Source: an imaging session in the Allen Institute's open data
# A motor cortex neuron that won its trials without clear signs of learning

For ten minutes, one neuron in a mouse's motor cortex controlled a water spout. The spout reached the mouse on 32 of 37 trials, travelled faster toward the end, and delivered rewards at nearly twice the early rate. That looks like a cortical circuit learning a new skill.

The cells suggest otherwise. The controlling neuron did no better after the start cue than at any other moment, and its largest bursts mostly came when they could earn nothing. The whole field slowly brightened, which carried the neuron's baseline toward a fixed threshold. The clearest change was in how much activity the cells shared. At rest, they rose together in surges lasting several seconds. During one spell of prompt drinking, the surges almost vanished and the cells became nearly independent.

## The circuit and the experiment

Excitatory neurons in layer 2/3 of motor cortex combine input from sensory cortex, thalamus and one another, and pass the result to the deeper cells that command movement. A brain-computer interface lets an experimenter choose one of them and make its activity matter. The brain must then discover, from the outcome alone, which activity is being rewarded.

It is known that mice can do this. In a preprint on this task, Daie and colleagues (2026) report that the chosen cell, called the conditioned neuron, typically increases its activity more than its neighbours do, though sessions vary widely. They also find changes in local connectivity. In their mice, success rose within the first 40 trials, about the length of this session.

Here, 25 hand-picked cells were imaged about 19 times a second, 125 µm deep in the primary motor cortex of a head-fixed female mouse aged nearly seven months. Her excitatory neurons made the calcium indicator GCaMP6m, which brightens when a cell fires. Activity is given as a percentage above each cell's slowly varying baseline. All 25 cells were followed for 4.3 minutes of rest, meaning simply that no task was running, and then for 10.3 minutes of the task. The animal's earlier training is not recorded.

Each trial began with a sound and the spout withdrawn. Whenever the conditioned neuron's brightness exceeded the threshold, the spout stepped closer about 0.4 s later, faster for a brighter cell. Nine steps within 10 s brought it into reach, and a lick then released water. The next trial waited until the neuron had briefly gone quiet. On trial 3 and trials 10 to 35, a free drop was also dispensed at the cue. The mouse sat in a tube, so there was no running to measure; licks and small shifts of the brain are the only evidence of movement used here.

## The conditioned neuron drove the spout but ignored the cue

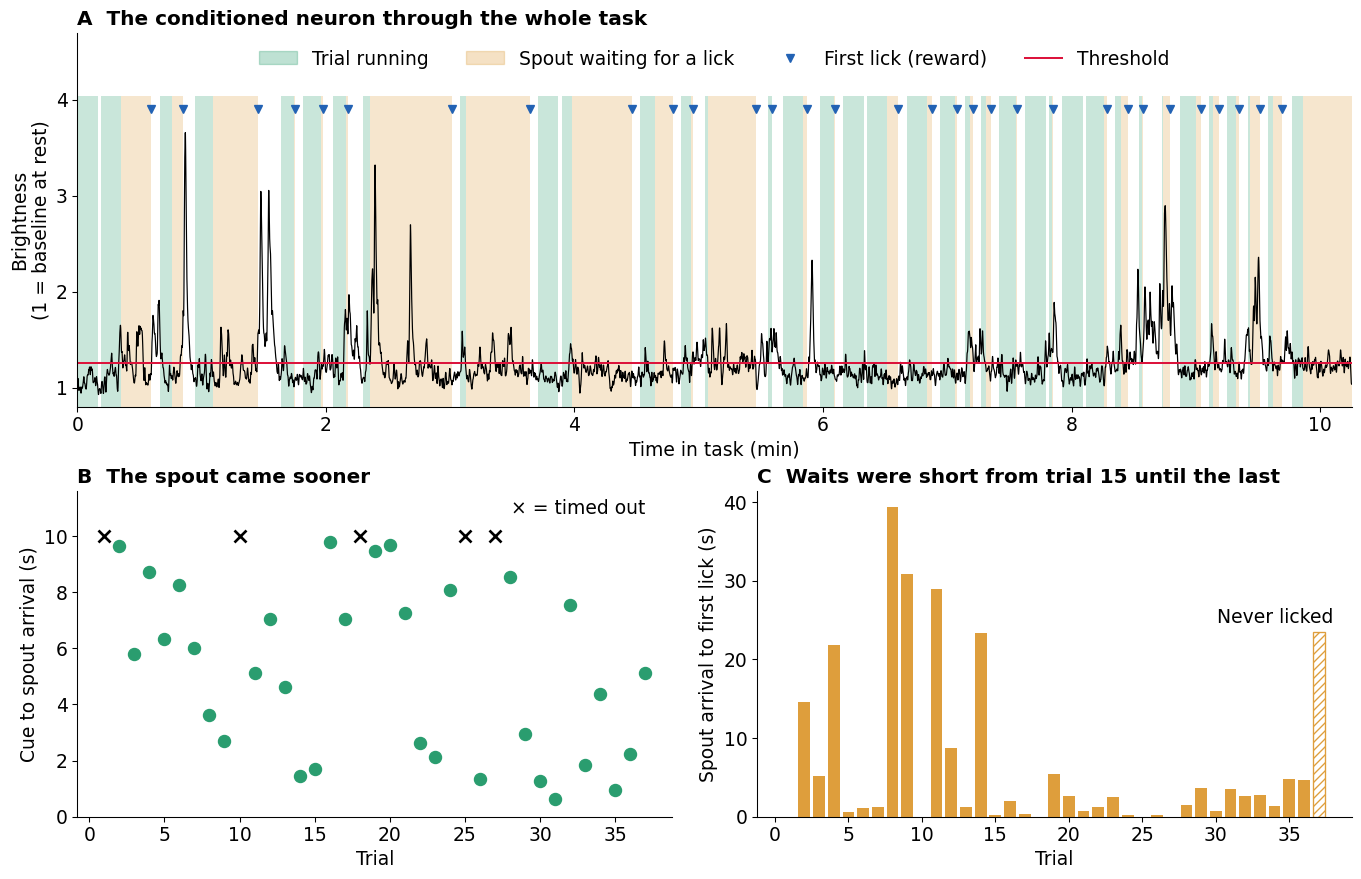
The link from cell to spout worked. The conditioned neuron's brightness, replayed through a simple copy of the stepping rule, predicted arrival times on held-out trials with correlations of 0.96 to 0.98. This makes it possible to ask what would have happened had the trials started at other times.

Almost nothing would have changed. Real trials succeeded 86% of the time, and so would trials started at random moments in the same recording. Mean travel time, counting failures as 10 s, was 5.7 s for real trials and 5.6 s for shifted ones. In the 2 s after the cue the neuron stood 12% above baseline, against 13% over the whole task.

The neuron was capable of much more. It produced 14 large bursts, exceeding 60% above baseline and reaching as high as 240%. Only two began while a trial was running, although trials filled a third of the time; the rules contribute, since rising activity soon ends a trial. Six began within 1.5 s of a first lick, where about two would be expected by chance. Its average activity in the 2 s after that lick was 24%. This was an occasional response: without the two strongest trials the average fell to 16%, and the typical reward evoked little. One guess is that its strongest input came from something the mouse sometimes did around drinking, such as adjusting its posture.

The fastest trials tended to catch the neuron already active. Its level in the second before the cue predicted travel time (rank correlation −0.59), and the four quickest arrivals, at 0.5 to 1.3 s, all began with the cell elevated. A calcium signal fades slowly, so activity just before the cue could still push the spout.

## A field-wide brightening supplied much of the improvement

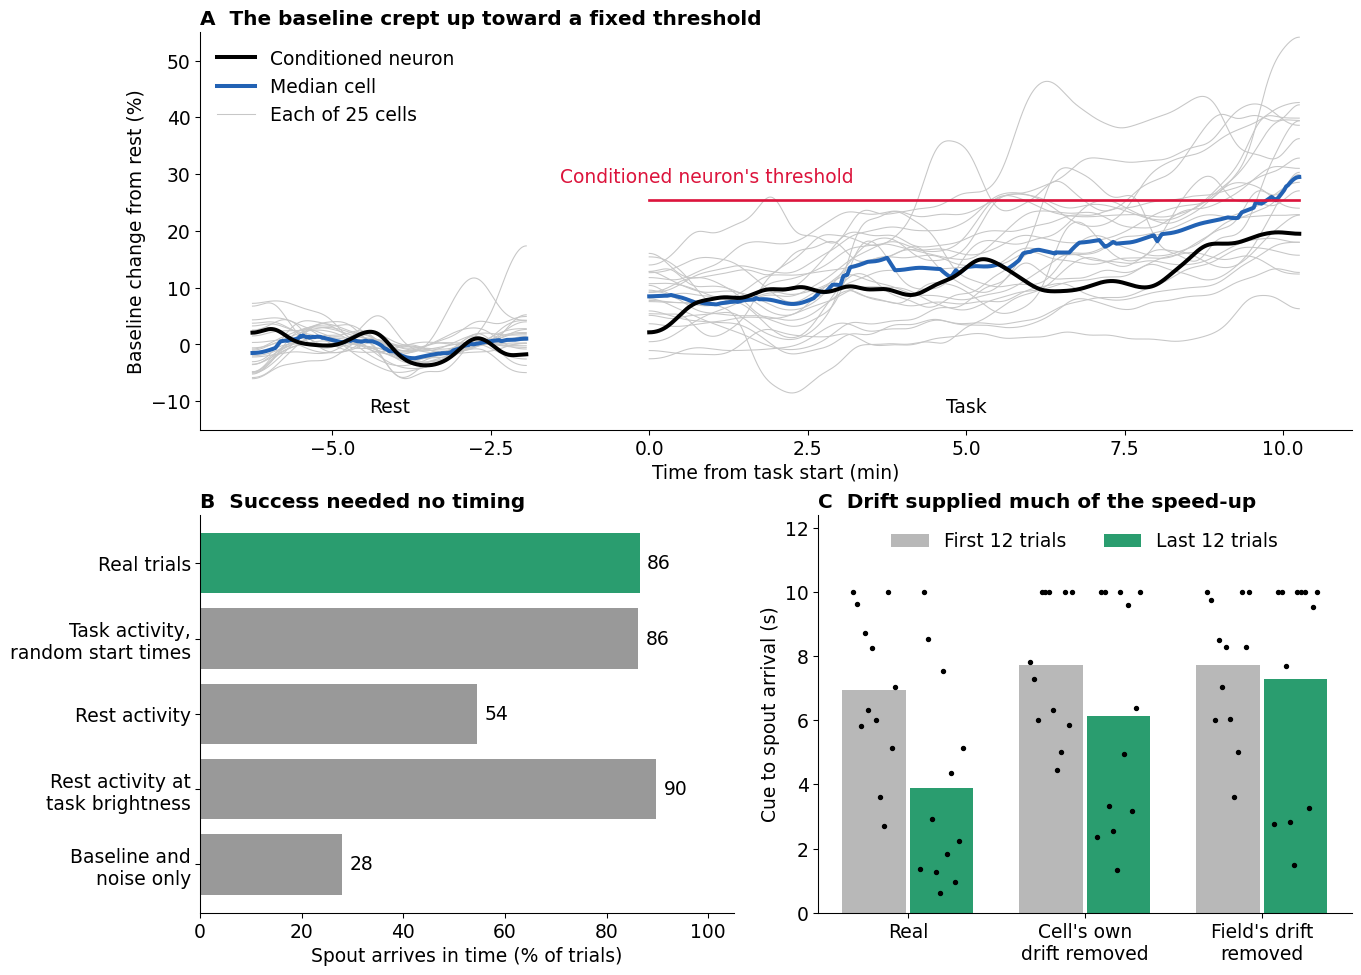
Mean travel time fell from 6.9 s in the first 12 trials to 3.8 s in the last 12 (p = 0.02). Over the same period, all 25 cells grew brighter. The median cell's baseline had held within about 2% during rest. It was 9% higher when the task began and 25% higher in the last minute. The conditioned neuron rose by 19%, somewhat less than the median cell.

The threshold never moved. It stood 26% above the neuron's baseline at rest, but only 6% above it by the last minute. Since noise from one image to the next was about 10% of baseline, noise itself increasingly moved the spout. A simulated cell with the same baseline and noise, and no bursts at all, succeeded on about 2% of the first 12 trials and 70% of the last 12, or about 40% with a slightly lower estimate of baseline. The neuron's own resting activity would have won 54% of trials as recorded, and 90% if scaled to its brightness during the task.

Removing the neuron's own drift shrank the 3.1 s improvement to 1.6 s. Removing the drift of the field as a whole shrank it to less than 1 s. Neither remainder was statistically reliable. Nor did the neuron steadily strengthen in the second before reward, where Daie and colleagues find the learned increase. Its trend there was near zero (rank correlation 0.05) and ranked 11th of the 25 cells.

Some evidence points the other way. Arrivals in under 3 s rose from one of the first 12 trials to seven of the last 12, and noise alone never produced one. At least three of the late trials stayed that fast with the cell's own drift removed. The neuron's activity just before the cue also tended to grow, with the second strongest trend in the group (p = 0.08). Learning may have been starting when the recording stopped.

The cause of the brightening is unknown. The imaging plane ended within 1 µm of its depth at rest, and cells gained roughly in proportion to their original brightness. That pattern suits an optical change, such as better light transmission to the tissue. A slow, widespread rise in firing as the animal became aroused and drank is also possible. Neither would amount to singling out one neuron.

## The reward rate rose because the mouse collected sooner

Early on, the conditioned neuron often delivered the spout to a mouse that did not take it. In the first 14 trials the median wait from arrival to first lick was 11.6 s, and the longest was 39 s. From trial 15 the median was 2.0 s (p = 0.02), and no collected reward waited more than 5.5 s.

Rewards rose from 2.2 to 4.0 per minute across this divide. The average trial cycle shortened by 12.3 s, of which 10.8 s came from shorter waits and only 1.0 s from faster spout travel. The mouse may have learned to notice the spout's arrival, or simply become more interested. The free drop's valve time was doubled on trial 15, so the experimenter's help could explain the change.

The good spell did not last. Through trial 33 the mouse took a median of ten licks per reward, at about 7.6 per second. On each of the next three trials it touched the spout just once, and the final reward sat uncollected for over 20 s until the recording ended. Satiety is a reasonable guess.

The long waits matter for the circuit too. Reward is thought to strengthen the right synapses only if they still carry some trace of their recent activity. In the early trials, the activity that earned the water often preceded it by tens of seconds. This would probably make a poor teaching signal, though the session cannot test that.

## Few cells followed the task

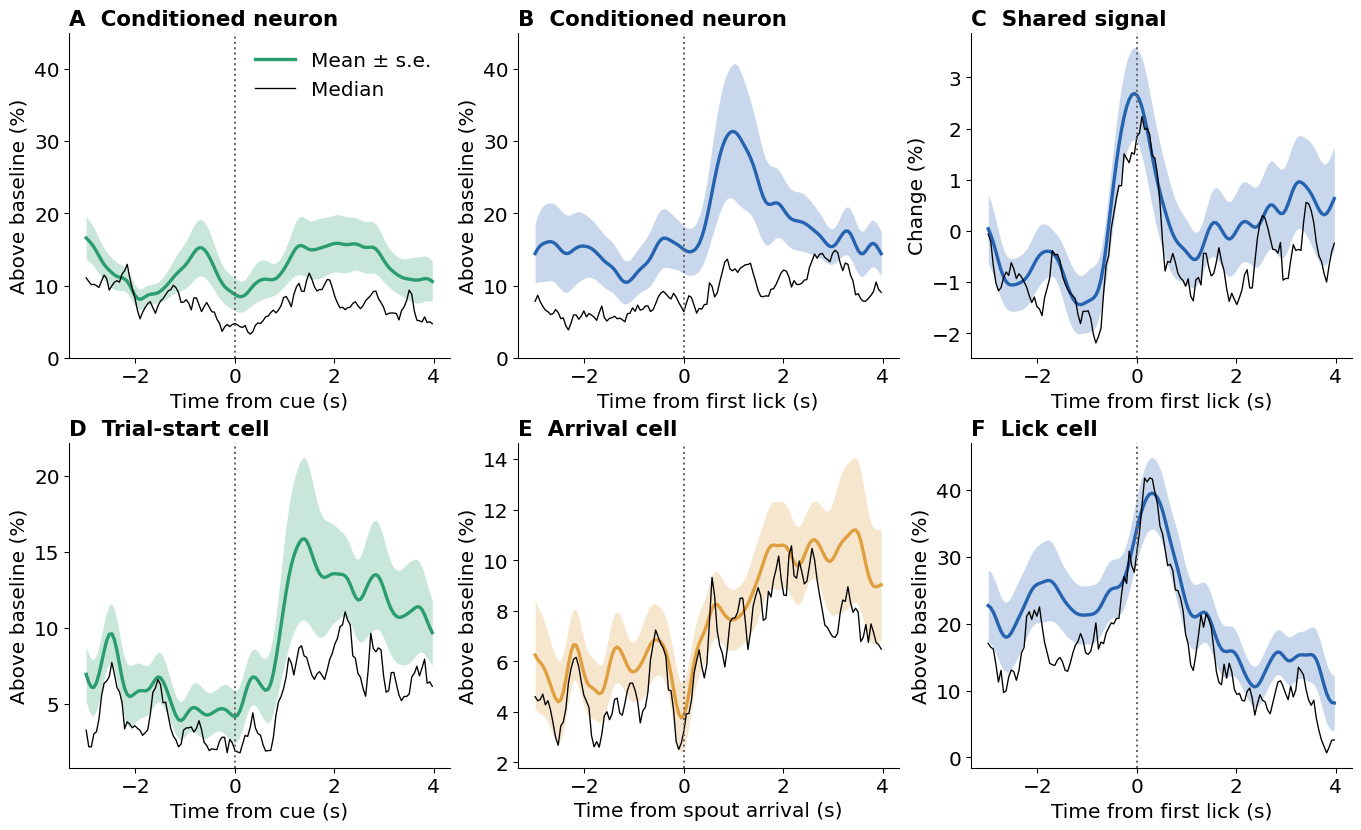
Three of the 25 cells had a time course locked to a task event, beyond what shifted event times produced and beyond the signal that all the cells shared. Only the third stood out however responses were measured. The conditioned neuron's response to licking was too sporadic to count.

One cell marked the start of a trial, but late. It stayed flat for most of a second after the cue and peaked at 1.4 s. It rose on 27 of 36 trials, by 9 percentage points on average and half that on a typical trial, with or without the free drop. The delay is too long for a direct response to sound, and better fits a movement that the cue or the retreating spout provoked.

A second cell climbed slowly by 5 points over the 2 to 3 s after the spout arrived, on 25 of 32 arrivals. The rise was 7 points when the mouse licked soon afterwards and 2 when it delayed. That difference could be chance, but hints that the cell follows the animal's response.

The third cell rose by 14 points at the first lick, on 21 of 31 rewards. It peaked 0.3 s after contact and sank below its earlier level within 2 s. Licking and water delivery began together, so either could be its trigger.

The shared signal, meaning the median across all cells, rose by 3 points at the first lick and barely changed at the cue. It peaked at about the moment of contact, so its rise began before the reward was released. It probably accompanies the movement toward the spout.

These responses were small beside everything else the cells did. Task events predicted at most 2% of any cell's fluctuations in held-out stretches, and nothing in the median cell. About half the cells showed no hint of a response of their own to cue, arrival or lick. Some of the most active, with events reaching 150% to 250% above baseline, had no reliable tie to the task. With so few trials, weak responses would have been missed.

## Shared surges came with movement and faded during prompt drinking

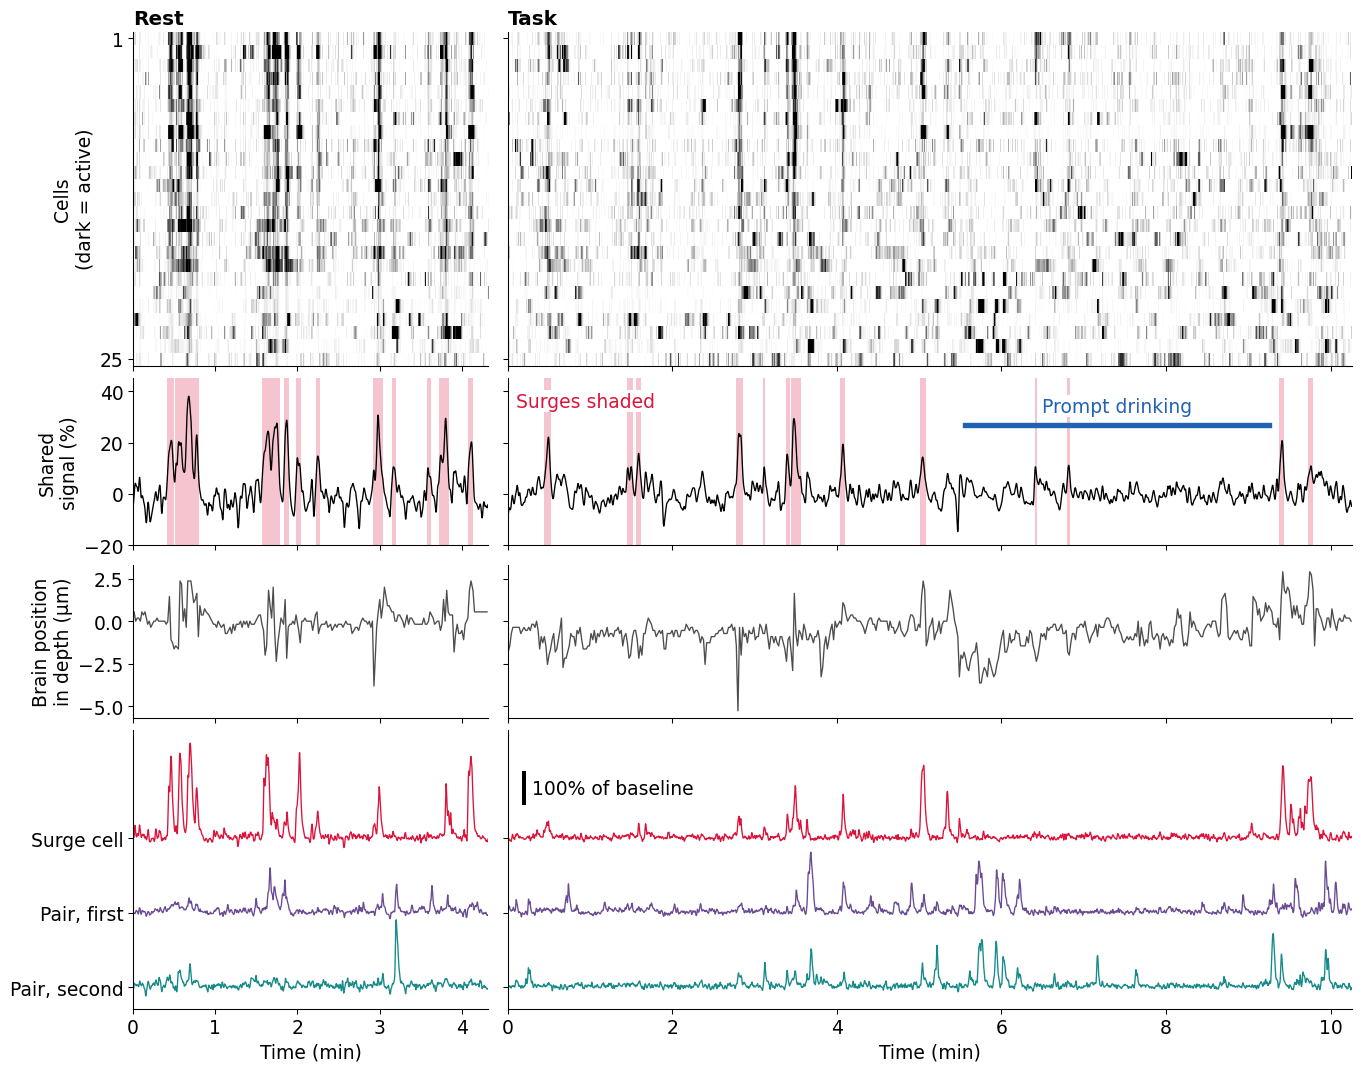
The largest collective events had no consistent place in the trial. In these surges, the shared signal rose more than 10% above its usual level, reaching up to 38%, and stayed raised for a median of about 4 s. There were 11 during rest and 13 in the much longer task. Cells kept roughly the same order of participation in both conditions (rank correlation 0.70).

Surges coincided with physical disturbance. The brain was displaced in depth by an average of 1.1 µm during them, against 0.2 to 0.4 µm at other times. A simple change of focus is an unlikely explanation, because the field brightened whichever way the brain moved: by 17% and 13% at rest, and about 6% each way in the task. More likely, the mouse moved its body, which both jostled the brain and excited motor cortex. Uninstructed movements are known to modulate neurons widely, and movement signals are especially strong in motor regions (Wang and colleagues, 2025).

Surges filled 26% of rest and 11% of the first 14 trials, when the mouse often left the spout waiting. Across trials 15 to 33, nearly four minutes of prompt drinking, there were two small ones, filling 2% of the time. Two more filled 13% of the last four trials, as licking collapsed. With so few surges, such a lull could arise by chance.

The average correlation between pairs of cells gives firmer evidence of a change: 0.42 at rest, 0.23 in the early trials, 0.08 during prompt drinking and 0.19 at the end. Rest remained more correlated than the task even outside surges, at 0.21 against 0.10. The conditioned neuron took part in this loosening. Its correlations with other cells ran from 0.17 to 0.44 at rest, and from −0.09 to 0.22 in the task.

Engagement is known to suppress shared cortical fluctuations, though ones much faster than these (Jacobs and colleagues, 2020). An attentive mouse may also make fewer large movements, withdrawing a common drive from the cells. This one did not simply hold still, since the brain shifted as much on average during prompt drinking as before (0.5 against 0.4 µm). The periods were marked out after the fact, and each occurred only once. The measurements also include light from the surrounding mesh of axons and dendrites, which may supply much of a surge: even the quietest cells gained over 10 points in those at rest.

## Surges favoured one cell and passed another by

One cell responded to surges far more than the rest. During those at rest it rose by an average of 104 percentage points, against 19 for the median cell, and its peak reached about 330% above baseline. It went almost silent through the spell of prompt drinking and fired strongly again in the last minute. A second cell followed it closely in both rest and task, with correlations of 0.81 and 0.76.

These two may belong to a group of neurons serving a particular body movement. They are also the cells most open to artefact, since the brain's position accounted for half or more of the stronger cell's variance and a third to a half of its partner's. Against a purely mechanical account, the stronger cell brightened with shifts in either direction, although unequally.

The lick cell stood at the opposite extreme. It fluctuated almost continuously and was the least coupled to the shared signal during the task (correlation 0.06, against 0.67 for the most coupled cell). It alone fell during task surges, by 9 points, but that is within its ordinary swings, and at rest it rose slightly with them. It may simply receive little of the input that drives the surges.

## Two cells burst together on their own schedule

Another pair was coordinated while most of the field loosened. Their correlation in the task was 0.62, second only to the two surge cells and far above the average pair's 0.17. Shifting one cell's activity in time never gave more than 0.15. The link held in both halves of the task and was untouched by removing the shared signal. At rest it was 0.42, no more than the average pair's, and they shared a single large event.

They are unlikely to be one neuron measured twice. Their image-to-image noise was unrelated, and each sometimes burst alone. Of one cell's 12 large events, seven had a clear counterpart in the other within a second, and the reverse held for six of ten. Chance would give about one in ten.

Several joint bursts fell in a single half-minute without surges, when the brain sat about 2 µm off its usual depth, but the correlation was still 0.50 without that stretch. Neither cell was reliably tied to a task event. The pair may share an input, excite each other, or take part in the same unmeasured action.

## What this session adds

In this one mouse, a small sample of upper layer 2/3 showed broad surges tied to brain movement, a few cells weakly tied to the task, and a tightly linked pair that followed neither. The balance among these shifted within minutes, perhaps as the animal's interest in the water came and went.

The session does not contradict the evidence that cortex can learn to drive a single neuron. Reward was often delayed, and the task grew easier unaided, which may have left the circuit little reason to change. It shows that high success, faster trials and a rising reward rate can all appear with no demonstrable change specific to the neuron being rewarded.

